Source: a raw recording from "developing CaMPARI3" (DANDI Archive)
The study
CaMPARI is a fluorescent calcium sensor that violet light converts permanently from green to red while calcium is high. Its fluorescence also dims reversibly on binding calcium, the opposite sign to GCaMP. To develop CaMPARI3, the authors expressed CaMPARI1 and candidate variants in mice with viral vectors and compared them by two-photon imaging of living visual cortex.

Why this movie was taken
It is one of many recordings for that comparison. Mouse phpV8-5 (P60) carries CaMPARI1 variant 8, from a retro-orbital PHP.N-capsid virus. It was imaged at 950 nm, 60 µm deep by the recording's name, during visual stimulation of unstored type and timing. Left: fluorescence. Right: same area, each pixel's fall below its 85th percentile in this clip, in noise units, from 1 (black) to 17 (white). The clip runs 0 to 59.6 s: 150 frames, each averaging 12 raw frames (30 Hz), smoothed in time and space. It is a 172x172 px crop of a 512x512 field, enlarged 2-fold, with crop and excerpt chosen from the authors' traces, so not random. Scale unrecorded. No motion or bleaching correction; noise, tissue movement, bleaching, stray light or vessel shadows can also show.

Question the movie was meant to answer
Does this variant's fluorescence change during visual stimulation, and if so where, when and how?

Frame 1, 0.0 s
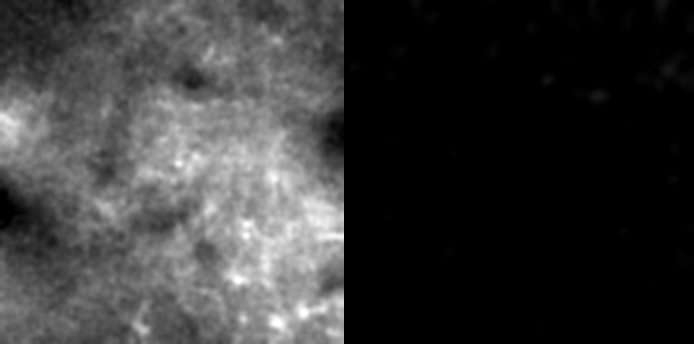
The tissue is living mouse visual cortex about 60 µm down, probably layer 1, where apical dendrite tufts of deeper pyramidal neurons intermingle with incoming axons and few cell bodies. The viral CaMPARI1 variant 8 fills this neuropil as a fine, diffuse mesh, with brighter puncta and short segments that are probably dendrites or axonal swellings in or near focus. The dark gaps exclude sensor, so they are probably blood vessels, their shadows, or unlabelled cell bodies. The promoter is not stated, so some glial label cannot be excluded.

When visual input drives these neurons, spikes and synaptic currents open calcium channels. Calcium then binds the sensor's calmodulin, and in CaMPARI this dims the fluorescence reversibly, so activity should appear as a dip that recovers as calcium is pumped out. The experiment asks whether this variant dips during visual stimulation, and whether single processes or the whole neuropil take part.

At the start the neuropil is close to its brightest for this clip, and the dip map is almost entirely black, with a few faint specks, mostly in its upper part. That shows relative quiet, not low calcium, because each pixel is judged against its own bright level within the clip. The clip begins about 92 s into the recording, so slow bleaching would already be under way, and any steady loss would make the first frames brightest whatever calcium does.

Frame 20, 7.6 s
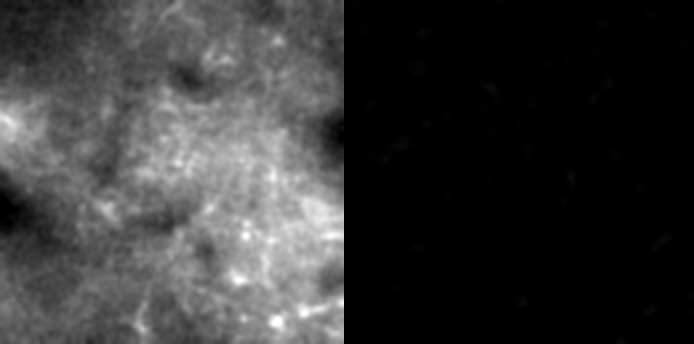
The neuropil loses fluorescence slowly from the first seconds, without a shared calcium response. By 6-8 s variant 8 is about 1% dimmer across the field and 3% dimmer toward the lower left, while the upper right has hardly changed. The dip map stays almost black because its reference is each pixel's own bright level, which under a steady decline lies close to these early values. A smooth loss with no step or recovery suits bleaching or slow drift better than a stimulus-driven calcium pulse.

The early specks have some structure. From 0 to about 1.6 s they cluster in the upper right mesh, partly along a thin oblique process that is 3-4% dimmer than it will be at about 3 s, and they have largely gone by 5 s. Calcium leaving that process could do this. However, a thin branching process at the upper edge, barely visible at first, also becomes distinct by about 4 s, so processes slipping into focus as the tissue moves slightly explains both at least as well.

Either the stimulus has not yet driven these processes, or their calcium changes are too small or sparse to stand out.

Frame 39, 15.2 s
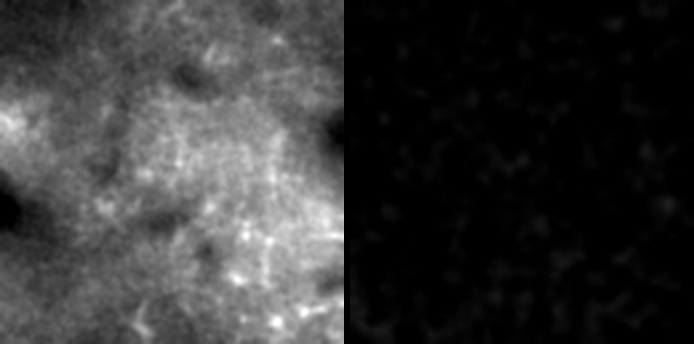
The neuropil goes on dimming at the same slow rate, and no calcium response has emerged. By about 14 s the field has lost 2.5% and its lower left about 6%, while the upper right has lost almost nothing. Until about 10 s the dip map stays almost empty. The faint patches of 11-13 s, more numerous by 14-15.2 s and commonest in the lower part, mark no new onset: the steady loss is only now crossing the map's lower limit. They change position between frames and follow no single dendrite or axon.

A calcium rise shared by many fine processes should dim them together within seconds and then recover. A constant slow loss fits bleaching better, but bleaching alone would not spare one side of the field, so a tilted drift, a deepening shadow or uneven illumination may add to it. The fine pattern of processes and puncta changes little over this interval, which argues against a large shift in focus.

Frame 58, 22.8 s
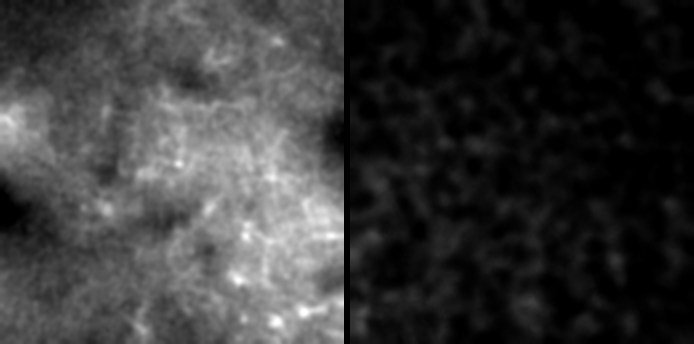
A patch of neuropil at the left end and upper side of the elongated central gap dims briefly, the first local dip to stand out. It begins at about 19.6 s, deepens within a second or so to about 7% on average, forms a broad oblique band at 21.2-21.6 s, and has recovered by about 23 s. Such recovery rules out bleaching here, and calcium entering and leaving a cluster of fine processes could produce it.

The whole patch dims by a similar fraction, its bright and dark parts alike. Nothing inside it brightens and its fine pattern persists, so a focus shift is unlikely. A bright spot beside the gap fades with the patch, leaving a thin oblique process easier to see. The gap itself darkens no more than the mesh at its left end, so a widening vessel is not shown. A passing shadow from blood above remains possible: in cortex expressing GFP, which does not report calcium, visual stimulation also dims two-photon signals through blood absorption (PMC12119086). Half the recovery takes about a second, quick for CaMPARI1, whose purified protein releases calcium at 0.29 per second (PMC6202339), but variant 8's rate is unknown.

The rest of the field dips by only about 0.5%, within its usual wander. The slow loss reaches about 4.5% overall and 9% at the lower left.

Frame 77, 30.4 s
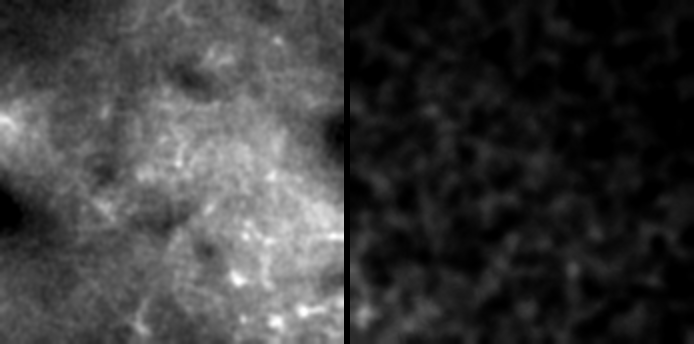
The same patch of neuropil by the central gap dims again, more weakly. The dip starts at about 24.4 s, reaches about 5% on average at 25.2-25.6 s, and fades more slowly than the first, ending by about 28.4 s. It is strongest at the gap's left end, at nearly 7%, with an oblique arm along the upper side and another over the gap itself; the mesh just below hardly changes. It therefore does not outline both sides of a vessel, as simple widening should. Again the dimmed core contains no brightening partner and its fine pattern is preserved, so local calcium entry, or a shadow returning to the same place, fits better than refocusing. Without the stimulus timing, this repeat cannot be tied to visual drive.

The weak dimming elsewhere has not recovered. It reaches about 5% overall and 11% toward the lower left, but under 2% in the upper right. It flickers in detail but lacks the common fall and recovery of a calcium transient, and favours bleaching plus a regional drift or shadow. A clear response shared across the neuropil is still missing.

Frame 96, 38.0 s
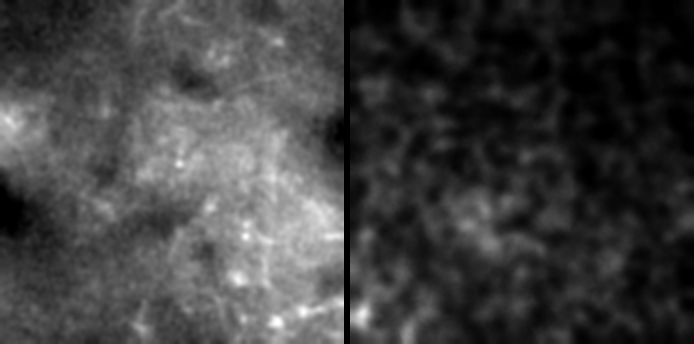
The patch of neuropil by the central gap dims for a third time, in the same place as before. It is steady from about 29 to 37.2 s, begins to dim at 37.6 s, and by 38.0 s has lost about 5% on average. Its recovery is not yet visible. The loss is deepest in the mesh and bright spot at the gap's left end, about 7%, and smaller in the gap's dark core, about 3%. A widening vessel should instead darken the gap's rim along its length. Light from labelled processes above and below the plane reaches the gap too, so dimming there does not exclude calcium. A brief shadow remains the main alternative; no vessel wall is resolved.

A thin oblique process in the upper right mesh brightens slightly relative to its surroundings from about 31 s and is clearer by 38.0 s. It may have moved into focus, or its calcium may have fallen.

The slow dimming elsewhere continues without recovering, reaching about 6% overall and 13% at the lower left, against 2-3% at the upper right, so bleaching with a regional drift or shadow remains likelier than stimulus-driven calcium.

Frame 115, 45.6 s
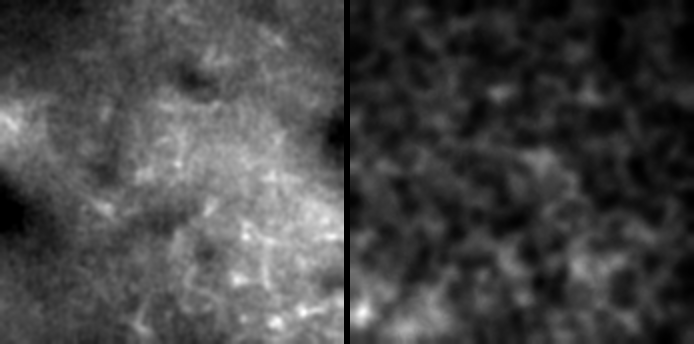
The third dip by the central gap peaks at 38.8-39.2 s and is over by about 41 s. It is the strongest, at about 9% on average and 11-12% at the gap's left end. It covers most of the ground of the first two, begins about 14 s after the second had peaked quickly on the first, and so follows no regular rhythm. The gap looks darker and broader, but its core loses only about 7%, less than the mesh at its left end, so the surrounding neuropil fading accounts for the look. No part brightens and the fine pattern is unchanged, which argues against refocusing. The fall and recovery are nearly symmetrical, each under two seconds. A sensor that releases calcium slowly would tend to fade in faster than it recovers, so a moving shadow stays a serious rival to local calcium entry.

The thin oblique process in the upper right mesh, brightest near 41-42 s, starts to dim at about 43.5 s and has lost several percent by 45.6 s, while a steeper neighbour becomes clearer; movement in depth is likely there.

A lower right patch steps down at about 40.4 s, but only by about 1%, barely more than equal areas elsewhere. The lower left loss reaches 15-16%, with the whole field down 8%.

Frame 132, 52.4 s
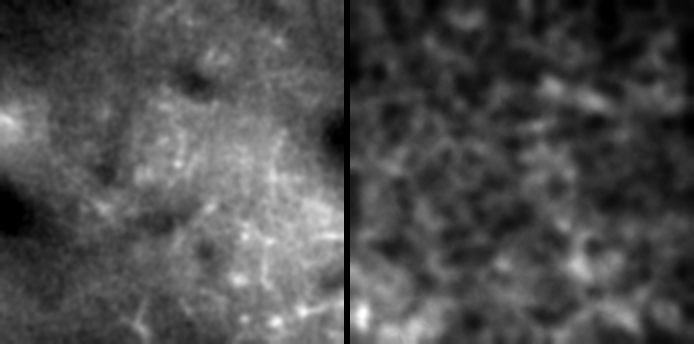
The thin oblique process in the upper right mesh carries the main change: it continues to dim and is about 7-8% below its brightest level by 48 s, staying there to 52.4 s. In the dip map it is a streak, weak at 46.8 s and distinct by 48.8 s. Its length and thinness could suit calcium in one dendrite or axon. But the pattern of processes around it changes as it fades: a steeper neighbouring process is clearer and the oblique one less continuous. The central patch, measured the same way, keeps its pattern. One process slipping out of focus as another enters is therefore the likelier cause.

The elongated central gap shows no fourth dip. Its surroundings are steady or slightly brighter than the slow decline predicts, most clearly at the right end near 48.0 s.

The neuropil as a whole goes on dimming, by about 9-10% since the start and 17% at the lower left, still without the common onset and recovery expected of shared stimulus-driven calcium. The lower right patch nearly recovers at about 49 s and then dims again, changing shape, by only 1-2%; neither its size nor its outline identifies a process.

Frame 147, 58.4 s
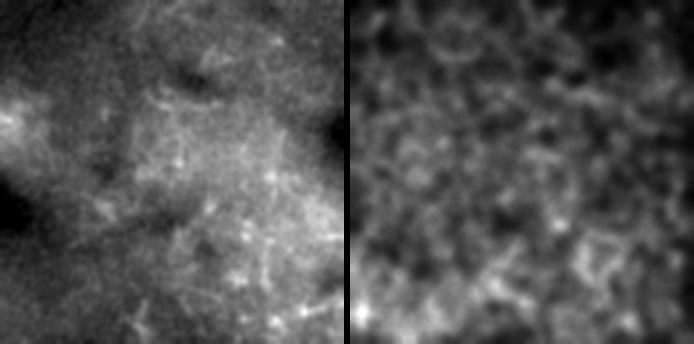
The neuropil shows one new local dip near the end, still with no response shared across the field. A branched, oblique patch in the lower central mesh begins to dim at about 57.6-58.0 s and is about 3% down at 58.4 s. It extends beyond a single thin process, and the fine pattern beside it shows no clear refocusing, so brief calcium entry in a few processes and a passing shadow both remain possible.

The oblique streak in the upper right mesh is deepest near 53 s, then weakens unevenly and is faint by 58.4 s, having regained about a third of its loss. This partial recovery argues against bleaching there. Calcium slowly leaving one process is possible, but the changed pattern of neighbouring processes persists, so movement in depth fits better.

The slow dimming reaches about 11% overall, 18% at the lower left and under 7% at the upper right. Bleaching with a regional drift or shadow remains likeliest. The lower right dip changes from a compact patch to a ring without following one dendrite, and is only about 2% beyond the general loss.

This clip does not show that variant 8 is insensitive: the drive may have been weak, or small dips hidden by movement, and stimulus timing is missing.

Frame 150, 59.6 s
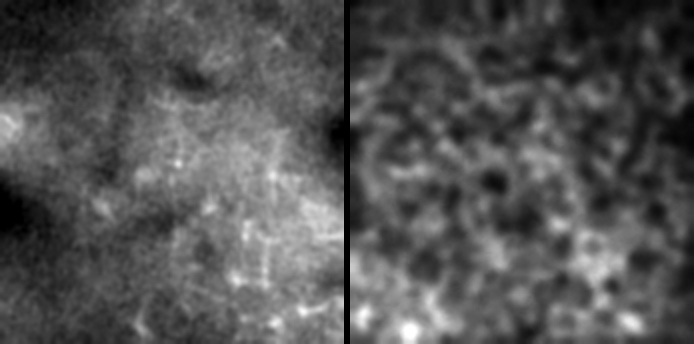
The oblique dip in the lower central mesh fades as quickly as it came: it is weakening by 58.8 s and almost back to its surroundings by 59.6 s, about two seconds from start to finish. Bleaching cannot recover like that. Brief calcium entry could, and so could a passing shadow; no clear refocusing accompanies it.

The rest of the neuropil ends with its slow, patchy dimming unresolved and no shared calcium response. The lower right dip partly fills its ring again and still traces no single dendrite. Dimming near the lower left corner persists. Much of the map's extra graininess probably comes from weaker time-smoothing at the clip's end.

Over the whole minute, then, fluorescence changes in two ways: a steady, uneven loss of about 11%, and brief local dips that recover. The dips around the central gap are the clearest, because they recur in one place without refocusing, yet calcium and a blood shadow remain hard to separate. Visual drive of variant 8 is neither demonstrated nor excluded; stimulus times and a calcium-insensitive reference would be needed.

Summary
Variant 8 labels a mesh of fine processes, probably dendrites and axons of superficial mouse visual cortex. When activity opens calcium channels, calcium should bind the sensor and dim it until pumps clear the calcium. The neuropil lost fluorescence steadily from the first seconds, about 11% by 59.6 s, from about 18% at the lower left to under 7% at the upper right; the dip map shows this only after about 10 s because of its own reference. One patch around the left end and upper side of the elongated central gap dipped three times and recovered: 19.6-23 s (about 7%), 24.4-28.4 s (5%) and 37.6-41 s (9%). A thin oblique process in the upper right mesh dimmed from about 43.5 s, was lowest near 53 s and partly recovered. A lower right patch dimmed unevenly by 1-2% from 40.4 s, and a lower central patch by about 3% for some two seconds near 58.4 s.

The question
The movie answers only partly. Fluorescence does change, and its place and timing are visible, but not its cause. The three dips by the gap, best seen at 21.6, 25.2 and 38.8 s, are the best candidates for local calcium. They return to the same place, dim bright and dark structures by similar fractions, brighten nothing within the patch and leave its fine pattern intact, so refocusing is unlikely. The gap itself darkens less than the mesh at its left end, so a widening vessel is not shown. A shadow from blood above the plane would look much the same: GFP, which does not report calcium, also dims in two-photon recordings of visual cortex during gratings because of blood absorption (PMC12119086). The upper right change came with altered neighbouring processes and is more likely movement in depth. No clear dip rose and recovered together across the neuropil. Because stimulus times are missing, a visual response is neither shown nor excluded, and variant 8 cannot be ranked from this clip.

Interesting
1. One patch dipped three times at irregular intervals. A dendritic tuft could do this: calcium signals in layer 5 tufts are usually shared by many branches (PMC6974354). Astrocytes also show local spontaneous calcium events in visual cortex (PMC4632942), if any carry the sensor. Half the recovery of the first and third dips took about a second, whereas purified CaMPARI1 releases calcium at 0.29 per second, a half-time near 2.4 s (PMC6202339). Either variant 8 is faster, or the dip is not calcium. Confidence that the dips are local and not refocusing is fairly high; confidence in calcium is low to moderate. A calcium-insensitive red filler and a plasma dye, imaged together, would decide.

2. The upper right process first brightened, then lost about 8-9% within ten seconds and partly recovered. Confidence in calcium is low, because its neighbours' pattern changed too. Fast volumetric imaging with the same filler would separate calcium from depth.

3. The slow loss was strongest at the lower left and hardly depended on local brightness. A second recording from this mouse lost about 12% in a minute, whereas clips from two other variant 8 mice lost 2% or less, so it belongs to the session or imaging conditions more than to the variant. Bleaching plus tilted drift or a changing vessel shadow is a reasonable guess. Repeating at several laser powers, with dark pauses and a reference filler, would test it.

